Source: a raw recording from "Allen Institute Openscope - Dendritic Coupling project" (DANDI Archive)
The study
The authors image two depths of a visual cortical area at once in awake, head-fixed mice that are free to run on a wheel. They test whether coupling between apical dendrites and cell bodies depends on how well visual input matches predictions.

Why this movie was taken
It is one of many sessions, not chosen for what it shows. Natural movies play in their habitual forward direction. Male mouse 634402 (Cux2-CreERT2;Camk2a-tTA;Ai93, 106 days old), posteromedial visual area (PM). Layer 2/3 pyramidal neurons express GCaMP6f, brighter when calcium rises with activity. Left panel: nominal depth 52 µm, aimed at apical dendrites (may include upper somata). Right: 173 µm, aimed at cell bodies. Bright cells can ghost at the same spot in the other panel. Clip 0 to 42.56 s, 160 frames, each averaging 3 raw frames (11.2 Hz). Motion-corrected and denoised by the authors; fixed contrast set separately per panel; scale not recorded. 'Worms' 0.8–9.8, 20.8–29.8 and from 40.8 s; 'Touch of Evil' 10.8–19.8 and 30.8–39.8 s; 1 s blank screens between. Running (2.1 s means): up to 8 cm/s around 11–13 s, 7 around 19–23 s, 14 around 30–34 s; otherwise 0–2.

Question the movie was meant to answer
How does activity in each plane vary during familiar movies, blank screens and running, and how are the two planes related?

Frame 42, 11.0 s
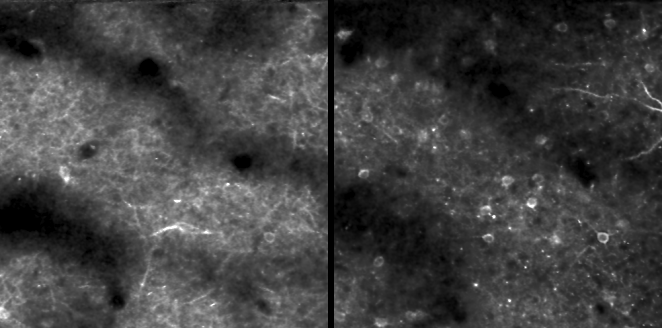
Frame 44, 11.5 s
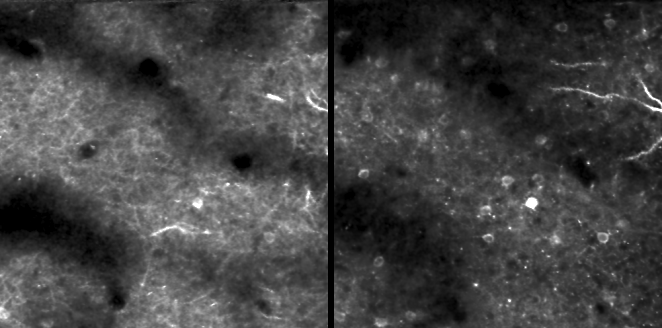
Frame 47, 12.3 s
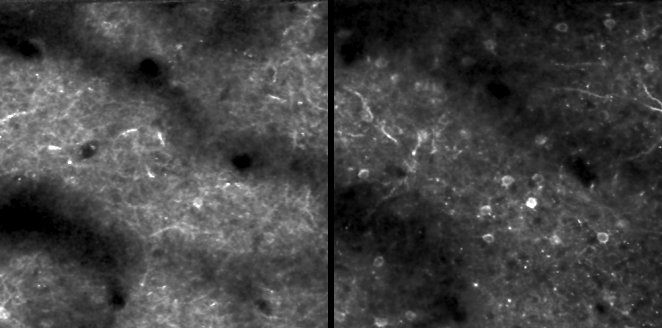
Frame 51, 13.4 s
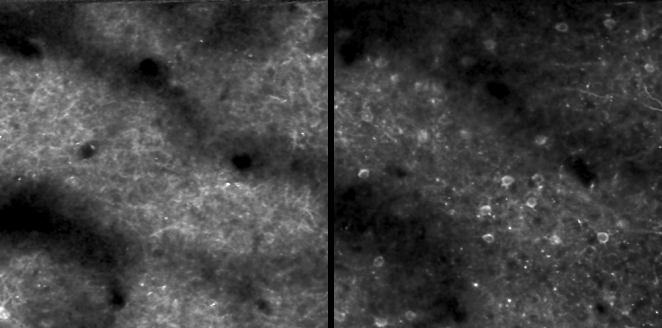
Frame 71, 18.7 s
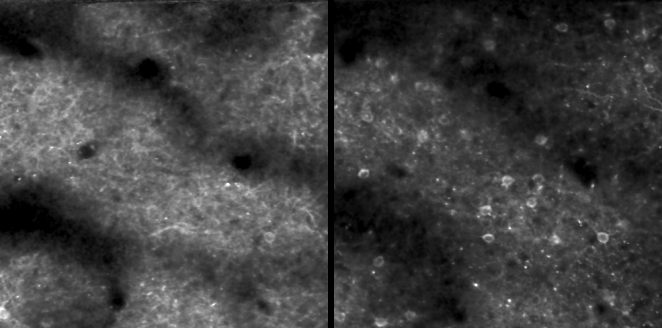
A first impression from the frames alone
One superficial dendritic branch flares just after film onset, for both films and with or without running. The arch is bright 0.2-0.4 s after the onsets near 10.8, 20.8, 30.8 and 40.8 s, with no deep structure beneath it to explain it as a ghost. The last flare came with the mouse nearly still, is brief (gone by 41.8 s) and leaves the presumed trunk quiet. The two films have different content, so a general transition signal is more likely than feature tuning. The signal could be screen change, onset surprise or a timed expectation. At the first onset (0.8 s) the arch is still dim at 1.1 s, when it was already bright at the other onsets, so the response is four of five and the exception needs explaining.

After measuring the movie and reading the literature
A dendrite flashes as each familiar film starts
In one clip from one mouse, a thin shallow nerve-cell branch lit up within about half a second of the start of four out of five familiar films, but three deeper spots flashed with it, no such response appeared in four other film clips, and in a later session two of those spots flashed about five seconds into the films instead.

The tests that would decide this could not be run: all onsets of the session, pupil, fine-scale running and raw stimulus times. The replication test that could be run came out against: none of four other film movies has a structure rising at four of five onsets, and in the same mouse and field 36 days later the matched branch ignores onsets.

Within this clip the observation holds. A shallow branch in area PM flashes at four of five film onsets, rising by 0.38, 0.47, 0.11 and 0.32 relative to its surround, and by 0.03 at the first. Peaks come about 0.4-0.6 s after onset. Across the whole field, 243 pixels rise at four or more onsets, against at most 24 in 1000 random sets of times. Light leak and lateral shift are excluded; movement in depth is not measurable. Three-frame averaging and denoising blur latency but could not create the spacing; the short excerpt could exaggerate reliability.

Three details change its meaning. Two branches overlap, and the trunk the first reader named goes with the other one, so its silence is no evidence of a local event. Second, three small deep spots fire at the same four onsets, though they also fire without the branch at 7.2 s. Third, the missed first onset belongs to the whole field: 51 pixels respond against 622 to 4513 later.

Running overlaps three of the four responding onsets, and a separate top-right dendrite responds at exactly those three. The case against running rests on one onset, 40.8 s. Both films evoke the pulse, but shared features of their opening frames are not excluded. Before the third onset the branch had also been climbing for about four seconds.

The later session adds a puzzle. Two of the three deep spots again follow the 10 s film cycle, in four of five cycles, but about 5 s after the listed onsets; the branch joins clearly once. A shifted event clock, a real change in tuning, or something mid-film are all possible.

What is seen: one branch and three spots locked to four of five onsets in one clip. What is inferred, at about 50%: a state-dependent response to the grey-to-film transition. Cause, shared parentage and any predictive role are untested. The nearest paper opened, PMC10192216, already reports average onset transients from grey in apical dendrites; what is left as new is a single-branch example with natural films, and an unexplained change of phase. Full-session averages with raw timestamps would settle both.

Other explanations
1) Running or arousal at film boundaries, as sole cause: about 18%. For: 2.1 s bins with running overlap three of the four responding onsets, none at the silent one; a separate top-right dendrite responds at exactly those three (+3.20, +1.32, +2.09; +0.03 at 40.8 s, +0.02 at 0.8 s); the other movies, which lack onset locking, have almost no running. Against: the arch and three spots fire at 40.8 s with running 0. Arousal without running is untested.
2) Shared low-level content in the opening frames of both films: about 12%. Cannot be separated here.
3) Position-in-cycle or timed expectation: about 8%. For: the later session's lock about 5 s after onset; the ramp before the third onset. Against: no such ramp before the other onsets; the main-movie lock sits at the transition.
4) Coincidence after choosing among many structures: about 6%. Random-time test 0 of 1000; binomial 3.7e-5 for one structure, about 0.012 after multiplying by 311 active components. But random times break any 10 s rhythm, and in other movies clusters locked to arbitrary phases reach 160 px (rec_15984682, phase 6.1 s) and 57 px (rec_15984104).
5) Optical artefact or out-of-plane motion: about 3%; small lateral shift only was measured, z motion cannot be. It may shape the fragmentary 31 s flash.
6) Other or undetermined, including shifted event times in one session: the rest.

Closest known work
Nearest, opened (passages): PMC10192216, the earlier OpenScope dataset of apical dendrites and somata. It says mean dF/F shows distinct transients aligned to grey-to-stimulus onsets and to offsets (Fig. 9 caption) and that many ROIs respond to stimulus onset. Same: onset transients from grey in apical dendrites of awake mice free to run. Different: Gabors and visual flow, ROI averages. Left as new: only one branch in PM doing this for two natural films in 4 of 5 onsets, and the later change of phase in two partner spots, which is unexplained.
PMC10860604 (opened, passages): pattern-violation responses in dendrites and somata; responses to counter-flow onset. No film-onset case in the passages read.
PMC6974354 (opened, passages): L5 tuft signals rise with visual stimulation and locomotion; branch-specific events <3%. Argues against calling this branch-only. Different layer, area, stimulus.
PMC10244179 (opened, passages): visual stimuli and LM feedback can drive local tuft events in V1 L5 cells. A possible mechanism, untested here.
PMC5883328 (not opened; search abstract): arousal changes mouse sensory cortex activity.

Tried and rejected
Light leak: dark pixels flat. Lateral displacement: <=0.15 px. Crosstalk at the same xy: no deep signal above the ring. Offset response: none consistent. Branch firing without its trunk: rejected, the trunk goes with the other arch. First-onset failure as a property of the branch: rejected, the field was quiet. Onset locking in the other film movies: none. Chance alignment: not supported by random-time sets.
Processing of the raw data: each panel is one optical plane, not a projection. Averaging 3 raw frames (0.27 s) blurs latency to about one frame but cannot create events at 10 s spacing. The authors' denoising may smear signal across neighbouring frames, so sub-0.3 s latency is not claimed; raw frames were unavailable. Clipping and gamma distort amplitudes (intensities were un-gamma'd; clipping remains). The excerpt is the main risk: 42.6 s, five onsets, start chosen 0.8 s before an onset, unknown history. It could exaggerate how reliable the locking is.
First averaging script failed on a variable name, rerun. A last literature search was refused.

